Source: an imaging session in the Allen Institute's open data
# A motor cortex neuron finds its timing, then falters, while its neighbours carry on

For two and a half minutes, one neuron in a mouse's motor cortex did just what was asked of it. A water spout was wired to its activity, and on 23 of 24 consecutive trials the cell burst as the trial began and brought the spout to the mouth. Then it faltered, and the reward rate fell almost to where it had started.

Two things make this episode more than a learning curve. At its best, the neuron was on average about as active as it had been before the task, when nothing depended on it. And three neighbours, which controlled nothing, took up the same timing and largely kept it after the neuron faltered. The session suggests that the mouse controlled a pattern of activity shared by a small group of cells, probably tied to a movement, and that the rewarded neuron was an unreliable member of the group.

## The circuit and the task

Excitatory neurons in layer 2/3 of motor cortex combine sensory and other long-range input with input from one another, and drive the deeper layers that send commands out of the cortex. In ordinary learning, nobody knows which of these cells must change. A brain-computer interface settles that by making reward depend on a single chosen cell, the conditioned neuron.

Other work on this task found that mice raise the conditioned neuron's activity within tens of trials, that most surrounding cells change little, and that local connections are altered afterwards (Daie and colleagues, 2026, bioRxiv preprint). That study concentrated on the first 40 trials of each session.

Here, 27 hand-picked excitatory neurons were followed 125 µm below the surface of primary motor cortex in a head-fixed, five-month-old male mouse, whose earlier training is unknown. They carried the calcium indicator GCaMP6s and were imaged about 19 times a second. Activity is given as ΔF/F, the fractional rise in fluorescence above baseline. A burst means a distinct calcium transient that at least doubled the fluorescence. Individual spikes were not resolved.

Each trial began with the spout withdrawing, followed 0.18 s later by a tone. Whenever the conditioned neuron's fluorescence exceeded a threshold, the spout stepped back towards the mouse, faster for brighter signals. Nine steps within 10 s brought it into reach, and a lick then released water. After a reward, the next trial waited until the neuron was quiet.

The session comprised nearly four minutes of rest, an 11-trial warm-up with easier settings, and 84 trials over 11 minutes with fixed settings. Of those 84, 73 were rewarded. The conditioned neuron's recorded signal, passed through the spout's control rule, reproduces the outcome of 83.

## The conditioned neuron changed when it fired

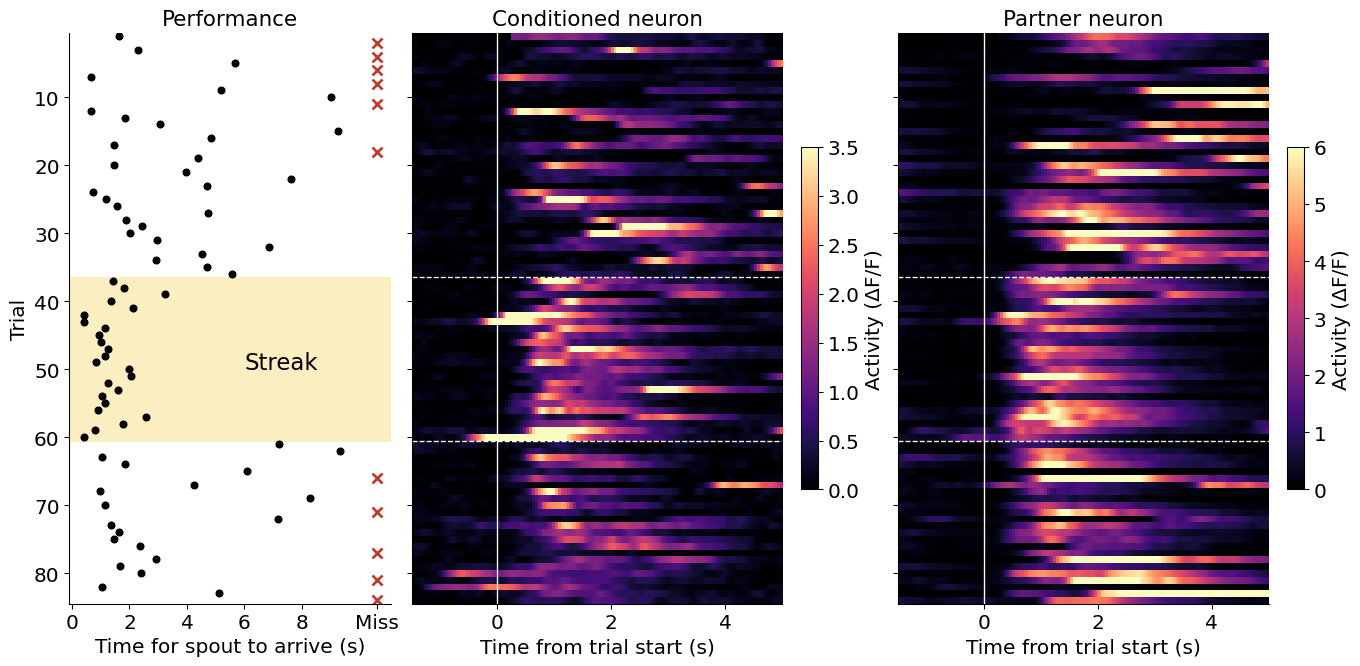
Performance rose and fell. In the first 24 trials the mouse succeeded 18 times, and the spout took a median of 4.8 s to arrive, counting misses as 10 s. The next 12 trials were all rewarded, with a median of 2.9 s. In trials 37 to 60, here called the streak, the mouse again never missed and the median was 1.2 s. In the last 24 trials it succeeded 19 times, with a median of 3.6 s. Rewards per minute went from 4.9 early to 9.5 in the streak and back to 5.4. The streak's boundaries were drawn after the fact, but no run so good appeared in 10,000 shuffles of trial order.

The neuron's bursts did not grow reliably. Their median height was 2.5 ΔF/F early and 2.8 in the streak (p = 0.54). They became more frequent, from 4.4 to 10.7 a minute, partly because trials came faster, and they moved to the start of the trial. A burst began just before or within a second of the spout's withdrawal on 5 of the first 24 trials, and on 23 of the 24 streak trials. In the streak, the median delay was 0.49 s, and half of the bursts began between 0.30 and 0.64 s.

A cell that simply burst every six seconds could look well timed, because each burst leads to a reward and then to a new trial. The two are hard to separate, since 20 of the streak's 24 waits from reward to the next trial lasted 4.1 to 4.9 s. But later starts tended to bring later bursts, and after the four longer waits, of up to 7.8 s, a burst still began about half a second after the spout withdrew. Timing also mattered in its own right. With trials started at random moments, the streak's activity would have needed 2.5 s to deliver the spout, against 1.2 s with the real starts.

The likely mechanism is that the start of a trial came to trigger an input that could already make this cell burst. Nothing here requires the cell itself to have become more excitable.

## Three companions gained the timing and largely kept it

One neighbour, here called the partner, responded more strongly than the conditioned neuron. Its rise over the first two seconds of a trial grew from 0.66 ΔF/F in the first 24 trials to 2.66 in the streak. The conditioned neuron's grew from 0.46 to 1.46. Two further cells, also picked out for their gains, went from 0.24 to 1.01 and from 0.17 to 0.47. The median neighbour gained only 0.05, so the change was concentrated in a few cells, but it was not confined to the rewarded one.

Of the conditioned neuron's 79 bursts, 66 began within a second of a partner burst, and neither cell consistently led. This was not one cell's light leaking into the other's signal, because the heights of their peaks were unrelated from reward to reward (rank correlation −0.17).

Nor was the partner merely reacting to a successful approach of the spout. On 35 trials in which the conditioned neuron produced no burst in the first two seconds, the partner still rose by 0.98 ΔF/F on average. On the five misses late in the session it reached peaks of 3.1 to 8.8. In the last 24 trials, the conditioned neuron's early response fell back to 0.58, close to its starting value. The partner's fell too, to 1.80, but it kept more than half of its gain, and the other two companions held at 0.99 and 0.49.

The partner's timing was not newly acquired, however. It had already responded to trial starts in the warm-up, with a rise of 1.6 ΔF/F, before weakening in the first trials of the main run. The group's growth may be partly the recovery of an existing habit.

The mouse's body probably took part. The brain shifted sideways by more than 1 µm, a sign of body movement, about a second into 9 of 23 early trials, 19 of 24 streak trials and 18 of 24 late trials. Larger shifts went with larger companion responses, even on trials in which the tongue had not yet touched the spout (rank correlation 0.36 within stages of the session).

A shared input would explain these observations. One guess is that the companions report the mouse's attempt, a movement or the command for one, and that the attempt recruits the conditioned neuron only some of the time.

## Four other cells fell quiet ten trials before the streak

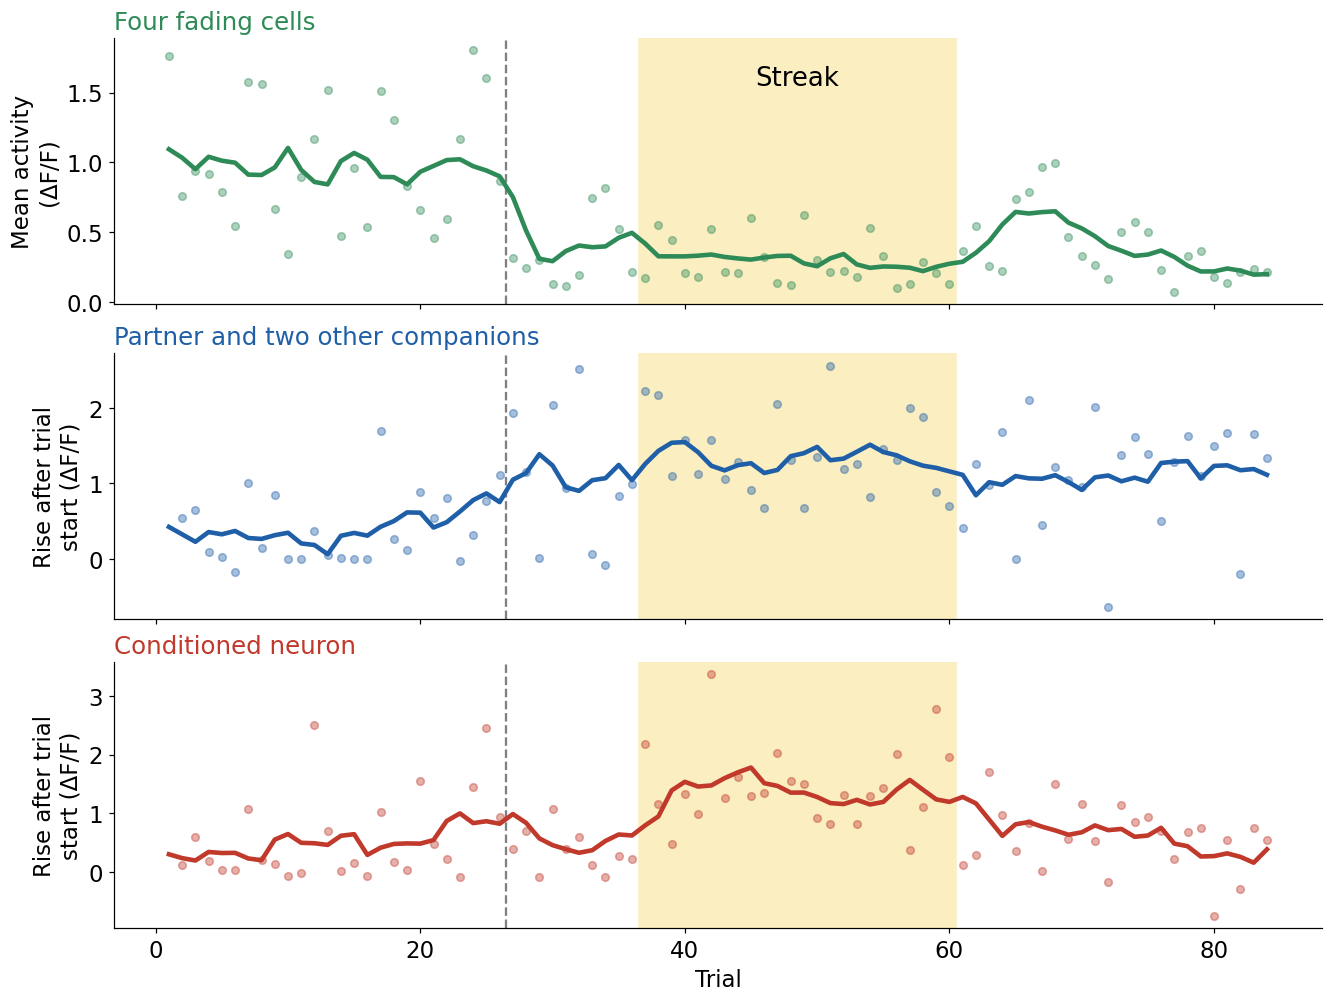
Four cells were highly active during the early trials and then dropped away together, each between trials 26 and 28. Their mean activity fell from 0.95 to 0.35 ΔF/F, about their level at rest. They were picked out afterwards, and two of the four drops are clearly beyond chance for a search through 27 cells. In the figure, dots are single trials, lines are running averages, and the dashed line marks the drop.

These fading cells had not slipped out of view. Two of them later produced transients above 8 ΔF/F, nearly as large as their early ones, and the group's decline largely held when moments at the same focal depth were compared.

The companions were strengthening at about the same time. Their mean early response was 0.40 in trials 1 to 26 and 1.04 in trials 27 to 36, a borderline difference on so few trials (p = 0.05). The conditioned neuron's was 0.56 and then 0.37, although it had briefly reached about 0.8 in trials 17 to 26, so the companions' lead is only suggestive. The streak began about 85 s after the fading cells dropped out. Across all 26 neighbours, mean activity stayed between 0.38 and 0.46 ΔF/F from one stage of the main run to the next. Activity was redistributed among cells, with no general increase.

The mouse may have abandoned one action and settled on another. Three of the four fading cells were active at rest when the brain shifted (correlations of 0.58 to 0.67). The mouse may instead have calmed down, although sideways brain motion did not decline. No pupil or body measurements were available to decide between these. The fading cells flared again in trials 65 to 68, early in the relapse. But quieting them was not enough for success, since they were quiet through the last 16 trials, which included four misses.

## The relapse was more than a dimming of the cell

After trial 60 the conditioned neuron burst promptly on 13 of 24 trials, far fewer than in the streak though more than at the start. Its median burst shrank from 2.8 to 2.1 ΔF/F, a borderline change (p = 0.01 to 0.06, depending on how small a burst is counted). The mouse still wanted water. It licked a median of 0.07 s after the spout arrived and made about 11 licks in the next two seconds, as it had at the beginning, compared with 12 in the streak.

The neuron also dimmed more than its typical neighbour, by about 5% at matched moments between trials and by a little over 10% at its darkest. The cause is unclear, since the estimated focal depth was the same in the streak and the relapse. Because the threshold was fixed, a dimmer cell had to do more to move the spout. Brightening it by 5 to 11% in a replay raises late successes from 20 to 21 or 22 of 24, so dimming could explain some of the outright misses. It does not restore speed. Trials finished within 2.5 s rise only from 12 to at most 15, whereas the streak, dimmed by 10%, still gives 22 such trials and no misses.

The shared drive therefore seems to have continued, as did the brain's shift at the start of each trial, while its hold on this one cell weakened. Adaptation after minutes of repeated bursting, stronger local inhibition or a small change in the mouse's action could each do that. These are guesses.

## Peak performance roughly restored the resting level

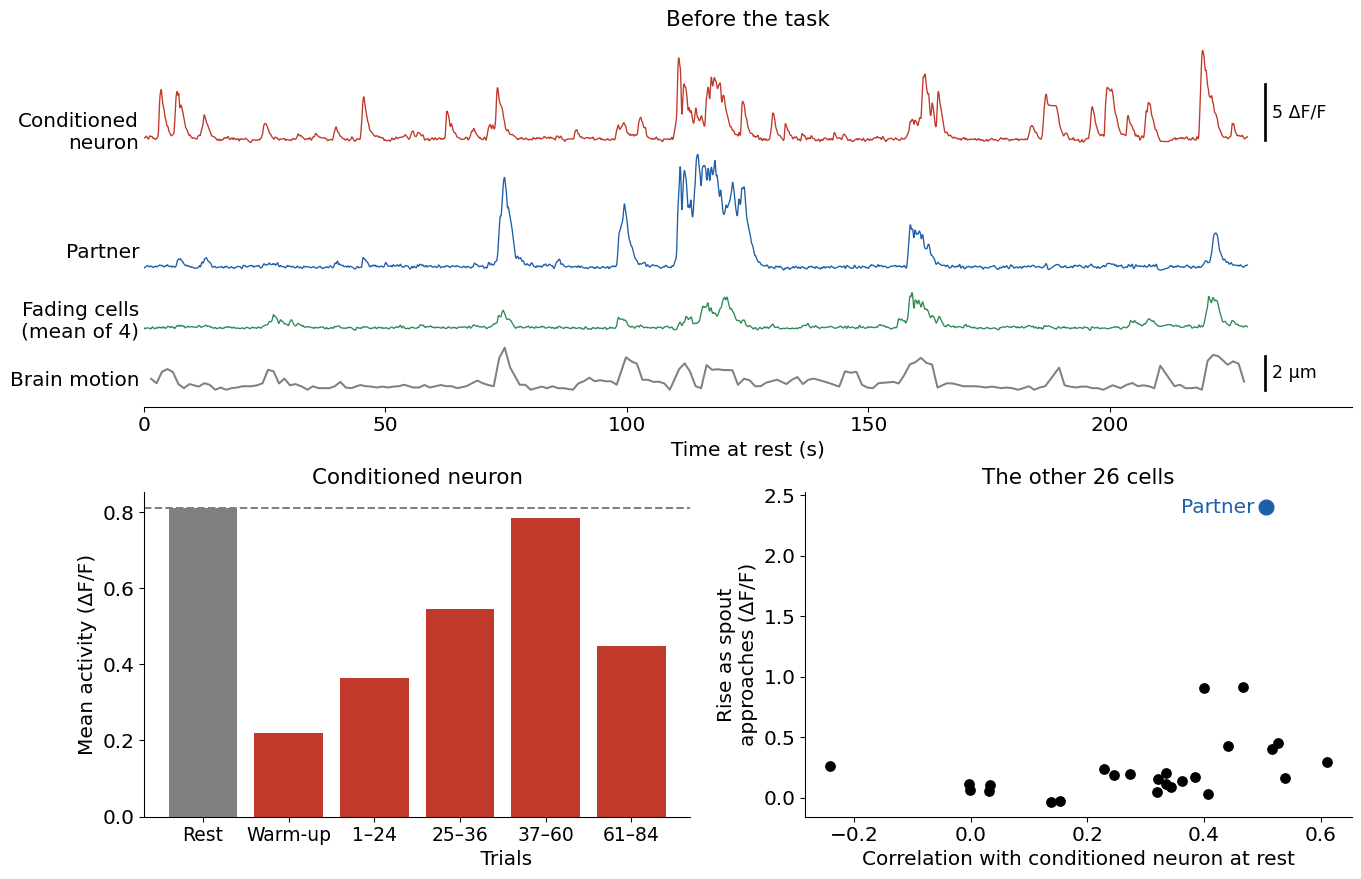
At rest, the conditioned neuron averaged 0.81 ΔF/F and burst 6.8 times a minute. When the warm-up began, less than a minute later, its mean fell to 0.22. It climbed to 0.36 in the first 24 trials, reached 0.78 in the streak and ended at 0.45. Each value is relative to the baseline of its own period, and in raw brightness the streak was 9% above rest. Measured from the first trials of the task, the cell doubled its activity. Measured from rest, it lost half or more of its activity and then got it back.

Conditioned neurons are usually chosen for being active, so some fall after selection is expected. The resting mean also owed much to five episodes of apparent movement, outside which it was 0.47. Still, against a common baseline, even the quietest stretch of rest as long as the warm-up averaged 0.48, compared with 0.31 in the warm-up. The neighbours as a whole did not fall (0.37 at rest and 0.41 in the warm-up).

Had the resting activity been connected to the spout, it would have succeeded on about 70% of trials, with a median of 5 s. That is almost exactly how the mouse performed in its first 24 trials. Success alone is therefore weak evidence of control here, and the speed of the streak is much stronger evidence. The warm-up makes the same point. All 11 trials were rewarded although only six contained a burst, because small fluctuations were enough to nudge the spout forward.

One guess is that entering the task put the circuit in a state that disfavoured this cell, and that part of the improvement was that state wearing off. Such a recovery cannot be the whole story, because it explains neither the precise timing nor the relapse.

## The task used groupings already present during movement at rest

The partner was nearly silent at rest except in those five episodes, each accompanied by a brain displacement of 1 to 2 µm. The conditioned neuron joined these episodes and was four times as active during displacement as during stillness. It also had many bursts of its own. The partner was active during only about a third of its resting bursts, compared with nearly nine in ten in the task. Since the partner was more often active in the task anyway, chance would give 17% at rest and 53% in the task.

The same continuity held across the population. Pairs of cells that fluctuated together at rest tended to do so in the task. The two sets of 351 pairwise correlations agreed at 0.45, well above shuffled cell identities and below the 0.65 found between the two halves of the task. Removing the background signal common to the cells did not weaken the agreement. A neighbour's resting correlation with the conditioned neuron predicted both its rise as the spout approached (rank correlation 0.55) and its gain during the streak (0.49).

This continuity came mostly from the moments of movement. When only the still 60% of rest was used, the agreement fell to 0.13, against about 0.39 for equally long samples chosen without regard to movement, and the two predictions fell to about 0.2, within chance. Nor did resting company guarantee recruitment. Some fading cells took part in the same resting episodes, yet they lost activity as the partner gained it.

Earlier interface studies found that rapid learning largely preserves existing correlations in motor cortex (Sadtler and colleagues, 2014; Golub and colleagues, 2018). This session fits that view, though here the preserved correlations may reflect shared movement signals more than local wiring. The conditioned neuron seems to have had at least two ways of firing, alone or with a movement-related group, and the task mainly drew on the second.

## Trials passed through three overlapping sets of cells

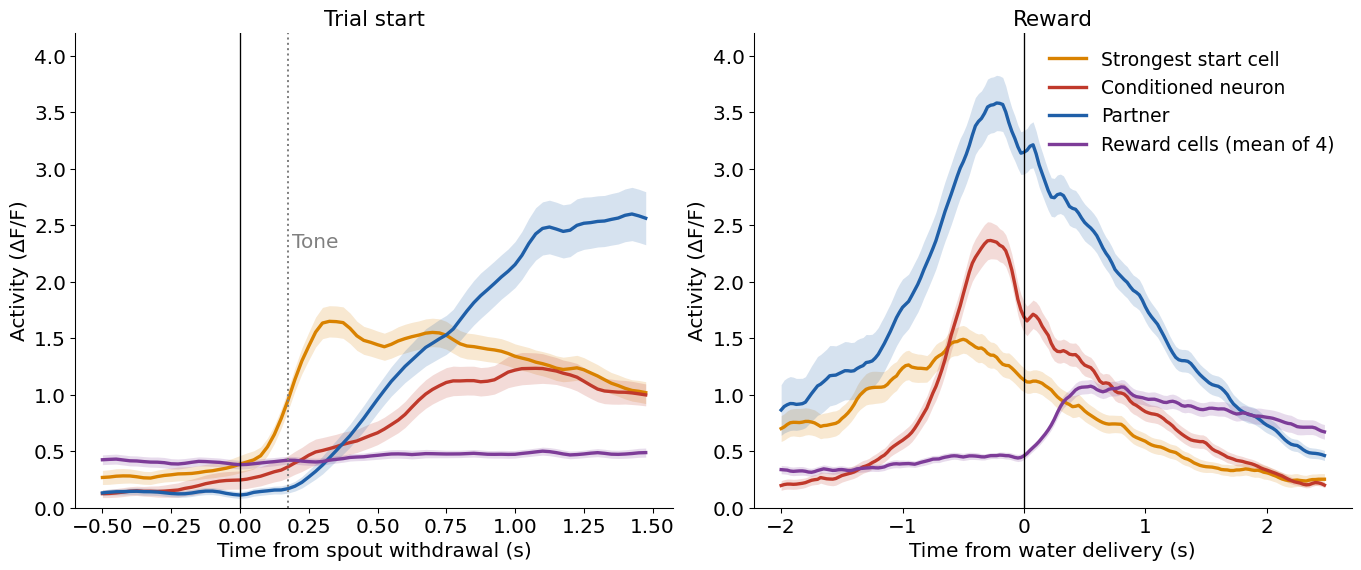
About a third of the 27 cells rose within half a second of the trial's start, beyond the shared background. Five of them reached half their peak only 0.14 to 0.19 s after the spout began to withdraw. That is about when the tone sounded, too early for the tone to have started the response. The strongest responded on 62 of 83 trials. These five also tended to respond to isolated forward steps of the spout, by 0.12 to 0.35 ΔF/F, whereas the partner barely did. They probably receive sensory input about the spout's motion, through the whiskers or the sound of its motor.

The conditioned neuron and its three companions came later, reaching half their peak at 0.54 to 0.84 s. Nine cells, including these four and some of the start cells, rose as the spout made its final approach. The conditioned neuron, whose bursts brought the spout, peaked about a quarter of a second before water arrived. So did the partner, and both declined while the mouse drank, so drinking did not drive them.

Four different cells rose after water delivery, three of them reaching half their peak in 0.23 to 0.27 s. Their mean rise was 0.55 ΔF/F, against 0.01 after 18 bouts of licking that brought no new water. Those bouts were shorter, so the cells could signal either the reward or vigorous drinking. Movement of the image is an unlikely source of the larger responses. The flicker locked to each lick was at most 0.13 ΔF/F, and the median neighbour rose by only 0.15 as the brain shifted at the start of streak trials.

Nine cells showed no clear rise at any of the three moments. Eight of them were nonetheless active, with 14 to 50 bursts each during the task. A few cells rose weakly before the trial began, but activity in that last second did not predict the trial's speed on held-out trials (correlation 0.05). So small a sample says little about the preparatory cells emphasised by Daie and colleagues.

## What this session suggests

In this one mouse, a fast and probably sensory signal marked the start of most trials, a small group of cells followed about half a second later, and other cells responded to drinking. Good performance came when the conditioned neuron reliably joined the middle group. The order of events does not prove that one set drives the next. Nothing here shows whether synapses changed, and the brain's shifts suggest that the mouse may simply have found a useful movement.

The session does show that the rewarded cell and the pattern around it can come partly apart within minutes. A record ending at trial 60 would have shown a neuron learning its task. With the preceding rest and the last 24 trials included, it shows a neuron regaining roughly its resting activity, tying that activity to the trial for a while, and then joining only intermittently in a pattern that its neighbours continued.

